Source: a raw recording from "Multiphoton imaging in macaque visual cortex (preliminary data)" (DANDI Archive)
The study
Visual cortex (V1/V2) of pig-tailed macaques was labelled with GCaMP6s by a viral vector and imaged in the living animal with two- or three-photon microscopy at several depths, while gratings of varied direction and spatial frequency were shown. The authors call the data preliminary.

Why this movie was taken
It is one of many recordings made to measure visual responses. Male macaque 134, 4 years old; AAV(PHP.eB)-CAG-GCaMP6s; three-photon (1300 nm) imaging of one plane 400 µm deep. One grey panel: GCaMP6s fluorescence, brighter as calcium rises in active cells and their processes; fine flickering grain is imaging noise. A grating is shown for 2 s about every 3.3 s throughout (12 directions, 6 spatial frequencies), but onsets and identities cannot be aligned to frames. The clip is an excerpt, 0 to 59 s, 201 frames (about 0.3 s each; clock estimated). Two raw frames are averaged per frame, with 1.8 px smoothing and a running mean of 3 frames, so fast changes are blurred. No motion or bleaching correction; fixed contrast, gamma 0.8. The scan was resampled to a square; scale not recorded; orientation may be rotated or mirrored.

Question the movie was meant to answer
Does fluorescence in this plane change during repeated grating presentation, and if so where and when?

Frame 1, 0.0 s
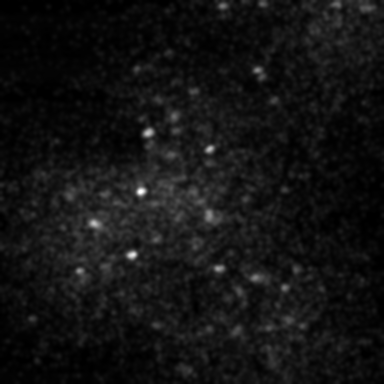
This plane lies 400 µm below the surface of macaque visual cortex, probably in layer 2/3, where neurons receive input from layer 4 and from neighbours through horizontal connections. When a grating matches a neuron's preferred direction and spatial frequency, synaptic drive makes it spike, voltage-gated channels admit calcium, and GCaMP6s brightens within a few hundred milliseconds, then fades over a second or more. Because gratings vary from trial to trial, a responsive cell should brighten on some presentations and stay quiet on others. The CAG promoter is not neuron-specific, so some labelled profiles could be glia.

At the start, about a dozen compact profiles stand out sharply, several in the central cluster, above many fainter ones and a patchy haze that is probably neuropil, the mesh of dendrites and axons. The darker tracts may be poorly labelled tissue or shadowed by vessels. With no recorded scale, the bright spots could be small somata, cut dendrites or autofluorescent lipofuscin granules. One frame cannot separate high calcium from high expression or autofluorescence: a spot that stays constant would suggest either of the latter, while one that rises quickly and decays more slowly would indicate activity. So this is a brightness baseline, not evidence of a visual response.

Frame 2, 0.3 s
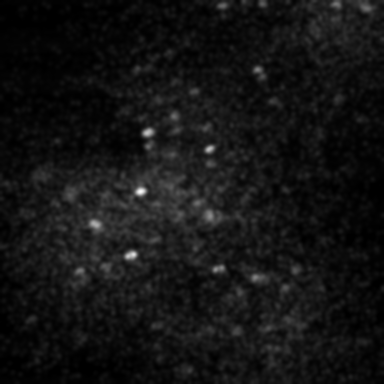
No cell in this plane shows a calcium response over this third of a second: the brightest profiles keep their places and nearly their brightness. That cannot yet tell steady baseline fluorescence from ongoing activity, because GCaMP6s takes longer than this to decay and the running mean makes neighbouring frames share data. A grating may or may not have been on the screen.

Several of the brightest profiles, including those in the central cluster, become slightly wider along the same axis, and one looks almost double. Cells that were firing would brighten in place rather than stretch together, so the tissue probably shifted slightly, as living cortex does with heartbeat and breathing, and averaging blurred the two positions. Some faint profiles strengthen while others weaken, including one just below a bright cell, but these changes are no larger than the photon noise. They would count as activity only if they kept building over the next second.

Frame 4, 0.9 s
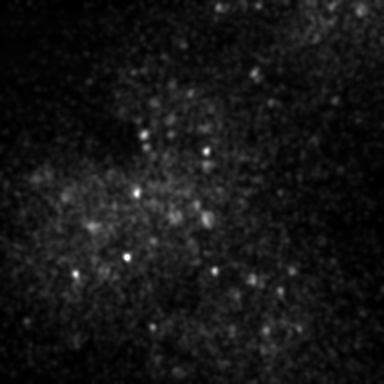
The cortex is shifting under the microscope and then settling, and during the same 0.6 s the neuropil in the labelled patch begins to brighten. The compact profiles smear into matching bent streaks, then sharpen as single spots displaced together by rather more than half a spot width. This supports the earlier reading that the doubled profiles were moving tissue. Heartbeat, breathing or a small movement of the animal could each push the brain this way.

The neuropil gain is clearest in the upper part of the patch. Sideways motion only moves light about, so a broad rise suggests calcium entering many dendrites and axons at once, though a small depth shift into more heavily labelled tissue is not excluded. Two broader profiles in the haze below centre, possibly somata, brighten with it, while one to their left fades as nearby spots sharpen. Calcium rising in the pair could explain this; so could cells moving into or out of the thin focal plane.

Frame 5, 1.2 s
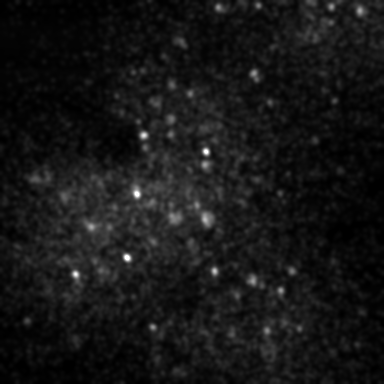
The neuropil of the patch keeps brightening, and a rounded profile, probably a soma, emerges at its upper edge where almost nothing stood at 0.3 s. The cortex has nearly stopped moving, so sideways blur cannot account for this. A profile just beneath one of the bright spots above the pair has also more than doubled since 0.3 s. Calcium entering several cells and the mesh around them would do this, as when a shared input excites a stretch of cortex; an axial shift could still contribute, because several structures change together.

The pair below centre holds its gain without rising much further, and the dimmer profile to their left stays about the same. The right-hand member now looks fuller and rounder, with one side brighter than the other. GCaMP6s is usually kept out of the nucleus, so a soma cut through its cytoplasm could look like this, but photon noise could too. The two brightest compact spots hardly change in total light, which fits processes or autofluorescent granules and shows that illumination has not risen.

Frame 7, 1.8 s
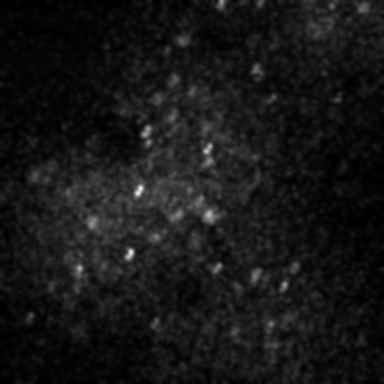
The neuropil and the newly emerged soma at the patch's upper edge reach their brightest yet, while the cortex begins to move again. The upper haze is well above its level at 0.3 s, that soma has brightened by nearly half since 1.2 s, and the brightest compact spots show no comparable gain in total light. A rise confined to part of the tissue and built over about 1.5 s fits a burst of calcium entry shared by processes and some cells. A grating could have driven it, and so could spontaneous cortical activity or a depth shift.

Over about half a second the compact profiles stretch and split into matching two-lobed shapes along one shared axis. Their peaks dim as the same light is spread over two averaged positions, so this is not calcium decaying. A second shift so soon after the first fits recurring heartbeat or breathing, though two episodes cannot establish a rhythm. Below centre, the right-hand soma stays bright while its neighbour loses nearly half its signal; falling calcium or depth could explain that. The profile further left changes little.

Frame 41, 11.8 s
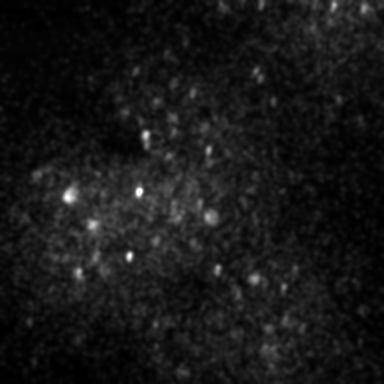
Two bursts of activity probably pass through this cortex between 1.8 and 11.8 s. The first fades: the soma at the patch's upper edge and the haze around it are back near their starting level by about 3.5 s, the rise and slower fall expected of GCaMP6s.

The second is larger. One cell on the left of the patch, barely above the haze at 9 s, starts to brighten at about 9.5 s and climbs steadily to become one of the brightest profiles at 11.8 s, about five times its resting contrast. Motion explains this poorly, because its total light rises while neighbouring spots are merely split. Repeated spikes admitting calcium faster than it is cleared would produce such a build-up.

The neuropil brightens with it across all the labelled regions, as do the right-hand soma and, more weakly, the soma further left. In mouse V1, gratings drive neuropil more reliably than single cells, but neuropil also fluctuates without stimuli (PMC5519560), so a preferred grating is possible, not shown. A depth shift could add to the smaller gains. The brightest compact spots change little in comparison, which fits autofluorescence or stable labelling.

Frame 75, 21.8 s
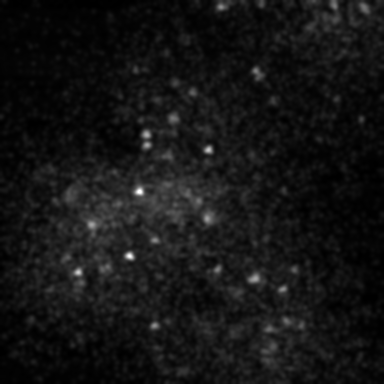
The left cell returns to rest within seconds, completing a calcium transient. From its peak at 11.8 s it loses half its added brightness in about 1.2 s and is near its resting level by 14.5 to 15 s. A climb of a little over 2 s followed by this smooth fall is what GCaMP6s shows when spiking stops and pumps and exchangers clear the calcium. The neuropil and right-hand soma sink with it, so the cell was part of a wider episode of activity. About three gratings pass in these ten seconds and the cell answers none of the later ones strongly, which suits stimulus selectivity, but spontaneous firing would look the same.

The tissue then moves: its largest displacement comes at about 19.5 s, and the lower member of a close pair beside the dark tract roughly doubles around 19 to 20 s, as a small depth change would cause. This follows the cell's decay by several seconds, so it cannot explain the dimming. The cell's dim outline remains in place at 21.8 s. The two brightest compact spots persist, so bleaching or a general loss of signal is unlikely.

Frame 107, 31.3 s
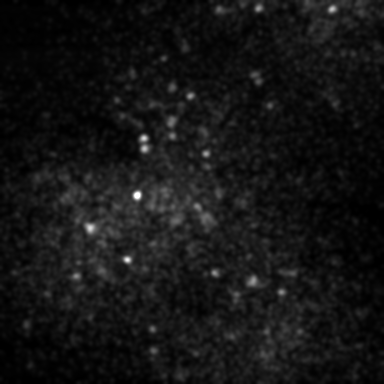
The right-hand soma brightens briefly in mid-interval, and later the cortex probably shifts in depth. Between 23.9 and 24.8 s that soma gains about 70%, then loses most of the gain within a second. Calcium entry is possible. But a few other profiles rise at about the same moment, including one beneath a bright spot above it and the soma near the lower-left spot, while the neuropil rises less than at 11.8 s, so a short axial shift remains a good alternative.

From about 28 s, structures change in opposite directions. The right-hand soma fades to a dim disc, the left cell sinks into the haze and several compact spots weaken, while the profile below the left cell strengthens and stays strong. The close pair brightens as two nearby spots dim. This pattern fits tilting or axial motion better than coordinated activity; raised calcium in the strengthened profile is possible but unproven.

The left cell shows no second response. Its earlier transient was over by 15 s, well before this drift, so the drift does not weaken that reading.

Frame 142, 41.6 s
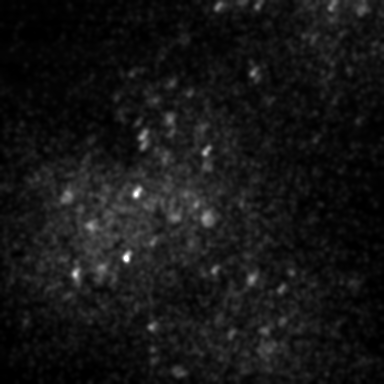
The focal plane probably moves back, bringing several quiet somata into view, and neuropil activity rises twice on a small scale. The right-hand soma is a clearer disc than at 31.3 s, the left cell re-emerges dimly from the haze, and the soma near the lower-left bright spot is easier to see. Meanwhile the close pair weakens and the profile below the left cell, strong through most of the 30s, loses nearly half its brightness by 40 s. Such mixed gains and losses, each confined to a spot or soma, suit a depth change better than coordinated firing.

The haze behaves differently. It swells in the far upper-right labelled region around 37 to 38 s, and in the central patch from about 40.5 to 41.6 s. A broad brightening of one region at a time resembles local neuropil activity more than the punctate exchange produced by refocusing, though depth could contribute.

When the tissue is sharpest, around 40.1 s, the right-hand soma is brighter along one side, not around a complete rim, so its nucleus cannot be identified. The left cell stays far dimmer than at 11.8 s.

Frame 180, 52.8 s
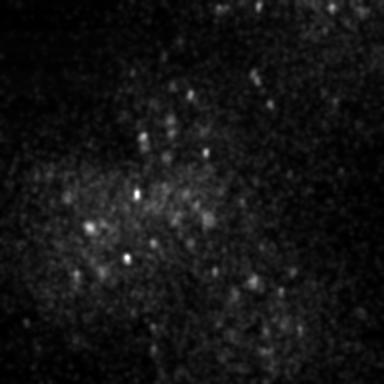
Several cells brighten together around 47 to 49 s, the most likely activity in this interval. The right-hand soma, the profile below the left cell and a small profile near the lower left of the patch climb over about a second and a half while the neuropil on the left of the patch brightens. By 49.6 s the right-hand soma, the small profile and the haze have fallen again. The right-hand soma and the profile below the left cell being bright at once is not the alternation seen when focus drifted, so calcium entry gains weight, though some compact spots also change and depth may contribute. The right-hand soma had risen briefly at about 42 s too, and the soma near the lower-left spot rises alone around 50.4 s.

At 52.8 s the profile below the left cell is fuller again than at 51.9 s, while the left cell and right-hand soma are dim, as at 31.3 s. That recurring combination suggests drift back toward a similar depth. The right-hand soma is again brighter on one side when sharpest. The two brightest compact spots persist, so general bleaching remains unlikely. Without stimulus timing, none of these changes can be assigned to a grating.

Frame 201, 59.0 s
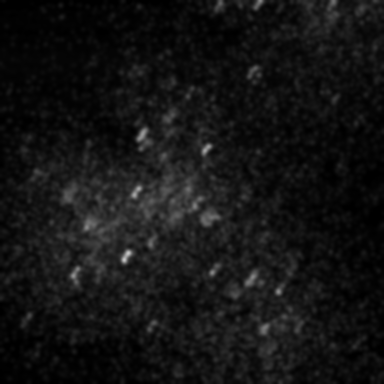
The cortex has probably shifted in depth again, and no cell shows a clear calcium transient as the excerpt ends. The profile below the left cell, bright at 52.8 s, is dimmer by 57.2 s, while the right-hand soma and then the left cell brighten to a peak between about 57 and 57.5 s. The central compact spot fades just as they do and others hold or strengthen, so refocusing explains the exchange better than firing, though calcium clearance in the fading profile and a small rise in the two somata remain possible. This reverses the 52.8 s balance and resembles 41.6 s.

By 58.7 s the right-hand soma and the left cell have softened while the compact spots stay tight, so slight axial drift is more likely than sideways blur. At 59.0 s sideways motion splits the spots together.

The left cell's late peak is less than half its 11.8 s brightness, so that earlier transient remains the strongest in the plane. Without repeats or stimulus timing, it cannot be called a visual response.

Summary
In visual cortex, a neuron driven by a preferred grating spikes, admits calcium and brightens its GCaMP6s, then dims over seconds as the calcium is cleared. In this plane, probably layer 2/3, one cell did this plainly. The soma at the left of the labelled patch began to rise at about 9.5 s, peaked at 11.8 s at about five times its resting contrast, lost half of that gain in about 1.2 s and was near rest by 15 s. It never again reached half that peak.

It did not act alone. Neuropil across all the labelled regions, and the right-hand soma, brightened and faded with it. An earlier episode, from about 0.5 to 3.5 s, raised the neuropil mainly in the upper and left parts of the patch and revealed a soma at its upper edge that did not reappear clearly. Smaller rises came around 37 and 41 s (regional haze) and 47 to 49 s (haze and several cells).

Much of the remaining change came from living tissue moving. The plane swung back and forth about every 1.95 s throughout, with the largest displacement near 19.5 s. From about 28 s, somata and spots repeatedly faded and returned in opposite combinations, as expected if the focal depth drifted. The two brightest compact spots persisted, arguing against general bleaching.

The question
Yes, fluorescence changes. The strongest change is the left soma's transient between 9.5 and 15 s. Its whole rise and fall are visible, it is far larger than drift later caused in the same cell, and the largest displacement came several seconds afterwards. The 0.5 to 3.5 s episode is the next best: a once-only soma within a broad, regional neuropil rise that sideways motion cannot make. The right-hand soma's brief rises (about 24.8 and 47.8 s) are possible activity but could include refocusing, and the profile below the left cell mostly tracks depth.

Whether any of this was visual is unresolved. The haze has no clear 3.3 s rhythm, but selective responses to varied gratings need not produce one, and activity shared across the plane can also be spontaneous. Grating times and repeats are needed.

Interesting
First, neuropil may be the more informative signal here. In mouse V1, neuropil responses to gratings are more reliable than those of neighbouring cells, yet neuropil also fluctuates coherently without a stimulus (PMC5519560). The regional brightening differs in kind from the punctate, two-way exchange seen during depth drift, so I am fairly confident it is not all motion, less sure of its cause. Stimulus-aligned neuropil averages, with a calcium-insensitive marker to track depth, would decide.

Second, the tissue oscillates at about 31 cycles per minute, unlike the 3.3 s stimulus cycle. One fixed frequency describes most of the fast motion, and two other recordings from this animal show nearly the same period. Such regularity suggests breathing, perhaps ventilator-paced; heartbeat aliased by slow sampling is less likely. Simultaneous respiratory and cardiac recordings would settle it.

Third, the two brightest compact spots keep roughly steady light. They could be lipofuscin, though this animal is young, or strongly labelled processes; my confidence in either is low. Emission spectra, fluorescence lifetime and a depth stack would separate them. The right-hand soma's brightness is often one-sided rather than a complete rim, so the movie does not establish a GCaMP-poor nucleus or whether this cell is a neuron or glia.

